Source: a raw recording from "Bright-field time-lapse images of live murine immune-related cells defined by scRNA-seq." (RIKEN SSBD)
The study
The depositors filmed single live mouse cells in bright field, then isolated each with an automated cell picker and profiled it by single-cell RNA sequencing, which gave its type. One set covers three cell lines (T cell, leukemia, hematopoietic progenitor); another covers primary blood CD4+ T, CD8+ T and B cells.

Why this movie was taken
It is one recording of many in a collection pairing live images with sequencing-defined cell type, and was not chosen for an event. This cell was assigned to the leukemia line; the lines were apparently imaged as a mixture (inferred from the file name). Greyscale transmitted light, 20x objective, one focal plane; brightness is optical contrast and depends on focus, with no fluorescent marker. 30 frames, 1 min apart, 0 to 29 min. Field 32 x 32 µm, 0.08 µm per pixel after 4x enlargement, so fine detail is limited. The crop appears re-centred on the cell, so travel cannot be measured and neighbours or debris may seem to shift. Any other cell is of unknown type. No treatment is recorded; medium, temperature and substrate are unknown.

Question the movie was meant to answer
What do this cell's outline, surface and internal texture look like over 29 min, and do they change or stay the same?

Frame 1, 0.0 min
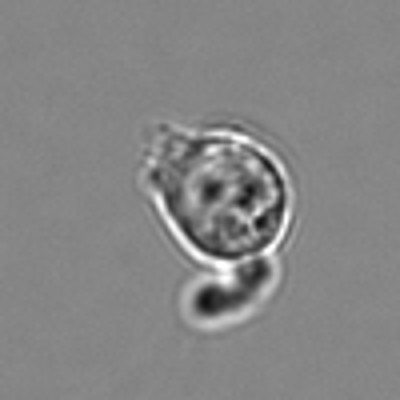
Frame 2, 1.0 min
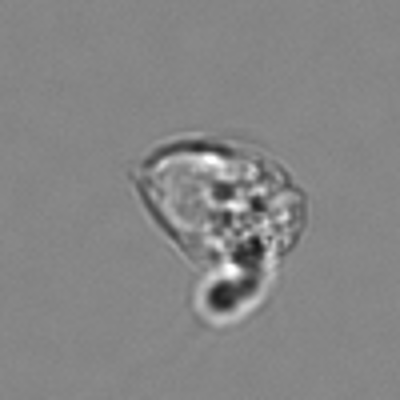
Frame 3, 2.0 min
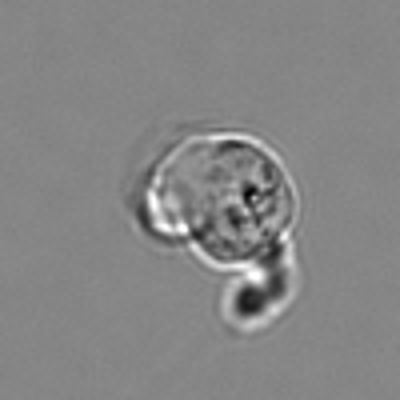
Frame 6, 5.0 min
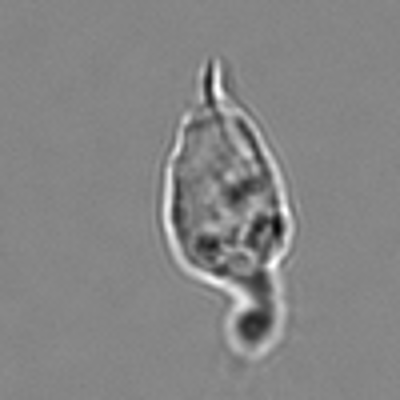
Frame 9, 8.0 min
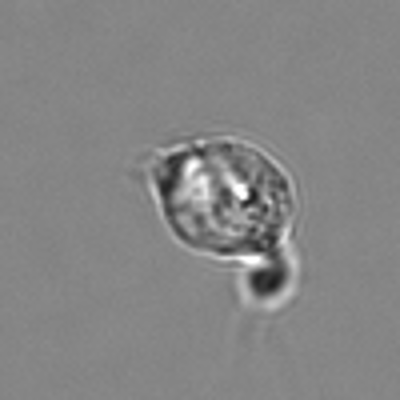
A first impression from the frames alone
The body alternates between long and compact on successive minutes, then loses this rhythm after it rounds up at 17 min. The cell is rounder at 0 and 2 min and stretched at 1 and 3 min. From 7 to 16 min the odd minutes (7, 9, 11, 13, 15) are the longer or capped states and the even minutes (8, 10, 12, 14, 16) the compact ones, with 6 min as the clear exception. An apparent period of 2 min is the fastest that one frame per minute can show, so the true cycle may be about 2 min or an alias of something faster. After 17 min the states last longer: stretched at 18-21, compact at 22, stretched at 23-26 min. This would be a contractile oscillation that slows or changes mode midway. The notes describe separate cycles but not this regularity. Oscillating actomyosin cortices are known in other rounded or weakly adherent cells; their role here is inference.

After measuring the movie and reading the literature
Cell's proportions alternate, but its length does not
In one leukemia cell held by a rear knob, the ratio of length to width rose and fell on nearly every successive minute for 16 minutes, but its length did not keep that beat, and one picture a minute in one focal plane cannot tell a real rhythm from irregular reshaping or tipping.

Two needed tests cannot be run: faster filming to establish a period, and a z-stack to separate shortening from tilting. No second stretching cell was found among five other movies. What follows concerns 1 cell.

The cell is polarised, with a small dark knob on a neck at one end, fine trailing fibres, and a changing front. It resembles a leukocyte held by its uropod, which is inferred. Aspect ratio runs from 1.08 to 2.01 and length from 13.6 to 18.9 µm; comparison cells average 1.05-1.20 in aspect ratio.

The claimed alternation is present in proportions. Over 0-16 min, 15 of 16 aspect-ratio steps go the claimed way (p=0.006), and 14-16 of 16 across 36 outline settings; allowing for window choice gives p=0.027. Its size is also above chance (median p=0.010). Fitted-ellipse length and width lean the same way (p=0.058 and 0.017).

It is not established in length, which the finding names. Maximum length gives p=0.34 and distance from the neck 0.42, with 11 and 10 of 16 alternating steps. Aspect ratio rises through 13, 14 and 15 min, and 14 min is the longest of these. The size test for aspect ratio gives p=0.11 after window choice. A planted one-SD alternation was found in at least 97% of trials, a half-SD one in only 33-50%, so a weak beat could be missed.

The switch at 17 min is weaker. Aspect-ratio alternation drops to 6 of 11 steps, but the change in smoothness has p=0.028 only at the chosen break, 0.12 otherwise, and length shows no significant change. The rim also turns dark then, so outlines differ optically.

Projection could have produced part of this. At 19 min one half of the body is in focus and the other is not, and rounder frames have higher contrast (Spearman -0.65), as tipping or true rounding would give. Yet contrast does not itself alternate (p=0.20), and aspect-ratio alternation survives its removal (p=0.032). No frames were averaged, but one-minute sampling can alias a faster or irregular motion.

I favour irregular amoeboid reshaping with some tilting (about 70%) over a true short cycle (about 20%). No mechanism was tested. The record says nothing on this, and no source paper was found. The nearest opened paper reports 2.5-3.5 min shape oscillations in Dictyostelium. What remains new is a possible alternation in one cell's proportions.

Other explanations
1. True cycle near 2 min, or an alias of something faster: about 20%. For: AR 15/16 steps, p=0.006. Against: maximum length and neck distance show none; 13-15 min break it. The deciding test, filming at 2-5 s, cannot be run here.

2. Tilting in depth changes apparent shape: contributes about 60%, accounts for most of the AR alternation about 10%. For: at 19 min one half is in focus and the other has a thick dark rim; at 17 min the cell is a dark-ringed disc; at 0-16 min low AR goes with high texture contrast (Spearman -0.65, p=0.005), which rounding and thickening would also give. Against: contrast does not itself alternate (p=0.20); AR alternation remains after removing contrast (p=0.032); AR is unrelated to rim brightness (-0.09). A z-stack would be needed.

3. Slowing or mode change at 17 min: about 7%. For: AR steps fall from 15/16 to 6/11; lag-1 p=0.028 at the chosen break. Against: p=0.12 with the break scanned, no length change, and rim appearance switches at the same time (bright or neutral to dark), so the outlines are not strictly comparable.

4. Repeated frames or flicker: under 2%. Frames all differ and background is stable.

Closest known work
Nearest: PMC2581918 (passages opened). Dictyostelium organises its shape into elongation, rotation and oscillation, periods 2.5-3.5 min, and cites centroid oscillation of 2-3 min. Same: minute-scale shape cycling in an amoeboid cell. Differs: organism, finer sampling and autocorrelation, many cells, and re-extension at an angle to the long axis. Left as new: only a possible AR alternation in 1 mouse leukemia-line cell.

PMC4709586 (passages opened): actomyosin droplets deform repeatedly but non-periodically (relaxation 7.8 s). Same: repetition without a period. Differs: cell-free, faster.

PMC7010256 (passages opened): human CLL cells with leading edge and uropod, filmed every 110 s. Same: polarised leukaemia cells. Differs: primary human cells; passages read give no shape period.

PMC2276041 (passages opened): T cells in collagen with uropods 3-5 µm long and paths without apparent rhythmicity. Differs: migration path in 3D, not body shape.

PMC2864235 (not opened; abstract): amoeboid motility as alternating expansion and retraction.

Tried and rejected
Knob removal by opening failed. Circularity at 0-16 min showed no alternation (p=0.85); area p=0.54. A whole-movie 5 min peak was not significant (AR p=0.26, maximum length 0.07), nor a 6 min peak at 18-29 min (p 0.06-0.08). Comparison outlines were automatic, checked by eye in 3 of 5, and one sometimes included a faint neighbouring particle. My first report called the beat absent outside one measure and did not count AR steps; checks made me soften that.

